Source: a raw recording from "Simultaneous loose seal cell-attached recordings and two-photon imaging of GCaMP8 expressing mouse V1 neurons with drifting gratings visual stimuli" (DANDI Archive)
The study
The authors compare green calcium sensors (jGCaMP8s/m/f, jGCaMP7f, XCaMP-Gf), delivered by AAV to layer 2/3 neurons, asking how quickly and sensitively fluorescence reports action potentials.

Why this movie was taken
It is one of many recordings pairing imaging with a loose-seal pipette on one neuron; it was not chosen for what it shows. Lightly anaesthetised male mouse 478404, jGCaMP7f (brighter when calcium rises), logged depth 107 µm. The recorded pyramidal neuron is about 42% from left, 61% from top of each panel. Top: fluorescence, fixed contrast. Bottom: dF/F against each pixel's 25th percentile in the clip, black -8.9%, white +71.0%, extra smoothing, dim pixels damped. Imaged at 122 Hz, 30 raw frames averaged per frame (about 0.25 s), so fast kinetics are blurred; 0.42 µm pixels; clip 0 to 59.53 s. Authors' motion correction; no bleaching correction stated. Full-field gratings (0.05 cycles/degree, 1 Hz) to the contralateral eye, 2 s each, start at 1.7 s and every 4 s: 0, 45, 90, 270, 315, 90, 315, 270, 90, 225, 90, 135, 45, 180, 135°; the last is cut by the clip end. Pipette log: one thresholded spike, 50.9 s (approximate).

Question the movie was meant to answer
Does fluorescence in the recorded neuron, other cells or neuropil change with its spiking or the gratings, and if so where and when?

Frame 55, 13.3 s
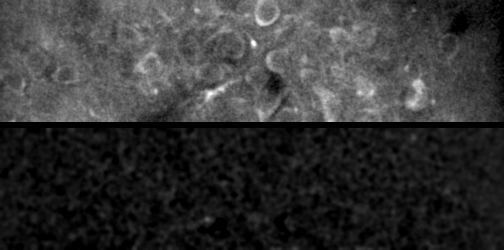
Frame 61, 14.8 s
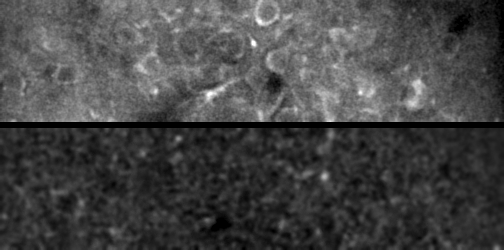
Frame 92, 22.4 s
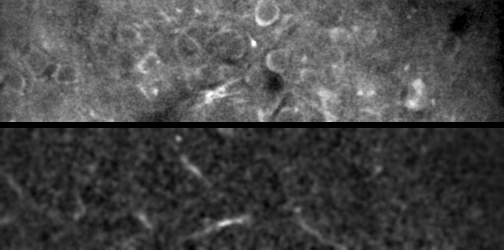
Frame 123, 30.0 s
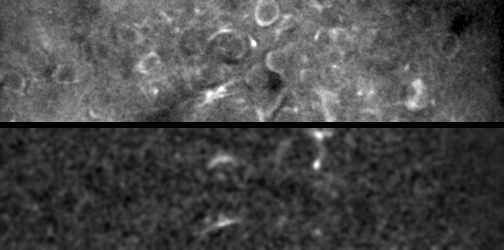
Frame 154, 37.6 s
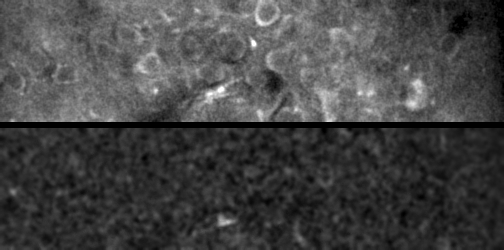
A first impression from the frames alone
One punctum lights during every 90° and 270° grating and in none of the frames shown for other orientations. Seen: a round spot returns to the same place at 10.1 and 11.8 s (90°), 14.8 and 15.3 s (270°), 22.4 and 23.6 s (90°), 30.5 s (270°), 35.7 s (90°) and 42.3 to 44.3 s (90°, lasting past offset). It is not evident in the frames shown for 0°, 315°, 225°, 135° or 180°, including 47.0 s when surrounding neuropil was at its highest, nor in quiet blanks. 90° and 270° are one orientation drifting in opposite directions, so it appears in all six presentations of one axis. Inference: it is an orientation-selective, not direction-selective, bouton, spine or dendrite seen end-on. The notes treated tuning as untestable and did not link these flashes.

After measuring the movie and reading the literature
A tiny spot answers one stripe orientation
A spot about 2 µm wide in one mouse's visual cortex brightened in all six showings of stripes of one orientation, drifting either way, and gave no sustained response in nine showings of other orientations, as already known for single nerve-fibre contacts there.

Layer 2/3 of mouse visual cortex is packed with axons and dendrites, and with the sensor in many neurons individual contacts can flash. The first reader saw one small spot near the top edge that seemed to light only for 90° and 270° gratings, judging from a subset of frames.

Three things could not be tested: which compartment the spot is, the same spot in a second recording (the other movie of this mouse is a different field), and kinetics at the raw 122 Hz. Two tests came out negative: locking to the 1 Hz drift, and a shared parent with a similarly tuned site (r = 0.36 within preferred frames).

The main claim survives in every frame of this movie. With a surrounding ring subtracted, the spot rose by 20-29% on average in 6 of 6 gratings at 90° or 270°, and by no more than 0.4% in 9 of 9 others. It is not strictly silent: with a stricter noise estimate, 4 of 146 non-preferred frames showed blips of about 10%, at 19.7 s and 28.3-29.0 s, both around 315° gratings. So "none" should read "no sustained response".

Because the spot was picked from a busy field, I chose the best pixel from one half of the gratings and tested it on the other. Both halves returned the same site, and it separated the held-out gratings cleanly. Shuffled labels over the whole field never came near it (4.7 against 0.66 noise units).

Averaging 30 raw frames and smoothing blur its timing and size, but cannot assign brightness to one grating axis. The effect is in the fluorescence panel, not only the dF/F panel, and holds in all nine measurement settings. The one-minute excerpt limits the counts: three directions were shown once and 270° twice. Image shifts were at most 0.1 pixel and equal between groups, and neighbouring spots did not change. The recorded neuron's only logged spike had no counterpart.

The reader's interpretation, orientation- rather than direction-selective, is supported for this one spot, with any weak direction preference unresolved. Its width of about 1.7 µm fits a bouton, spine or end-on neurite; that choice is inference.

It is not unique. Other spots here prefer the other axes, and 5 of 5 other movies contain a weaker axis-selective site (p = 0.001-0.006). The source passages I read report tuning for cell bodies, not such spots. Orientation-selective boutons in V1 have been mapped by the thousand (PMC8918919), there in thalamic fibres. What remains is one clean instance from local labelling, ordinary in kind.

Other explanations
1. Dendrite or axon seen end-on: not excluded (about 30%). A second site at (87,77) shares the axis, but within preferred frames correlates only at r = 0.36, so a shared parent is not established.
2. Neuropil or scattered light: under 3%. The ring is nearly flat when the spot lights (-0.8 to +6%) and rises to 13% when it does not.
3. Stimulus-locked movement or focus shift: under 2%. Lateral shifts are at most 0.1 px and equal; neighbouring static spots do not change. Axial motion was judged only through those neighbours.
4. Chance choice among many spots: under 1%.
5. Screen light leak: under 1%; one spot only.
6. The recorded neuron: not the source of these responses; its one logged spike (50.9 s) had no counterpart.
7. Averaging or display processing: under 1%, see full report.

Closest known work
PMC8918919 (opened in part) is nearest: LPN and LGN boutons in mouse V1, GCaMP6s, bouton circles with ring subtraction, sharply orientation-selective boutons in layers 1 and 2/3 (n = 2,818 LGN boutons in layer 2/3, 35.6% of LGN boutons there orientation-selective). Same: micrometre spots, orientation tuning by calcium imaging. Differs: known thalamic fibres, whereas here the sensor came from local V1 AAV. What is left as new: only this one instance.
PMC5519560 (opened in part): neuropil patches of about 15 µm and more carry direction information; coarser scale.
PMC3777791 (Chen 2013): tried, not in the open collection; I recall tuned spines from memory, a lead only.
PMC6879601, PMC8572142: abstracts only.

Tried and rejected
Motion, focus, saturation, neuropil contamination; choice of ROI and subtraction weight; chance by whole-field shuffle, circular shift, held-out halves and omnibus shuffle over axes. Not shown: 1 Hz locking, shared parent neurite. Not possible: same spot in the 129 µm movie, a different field; raw 122 Hz analysis, as only averaged frames are available.

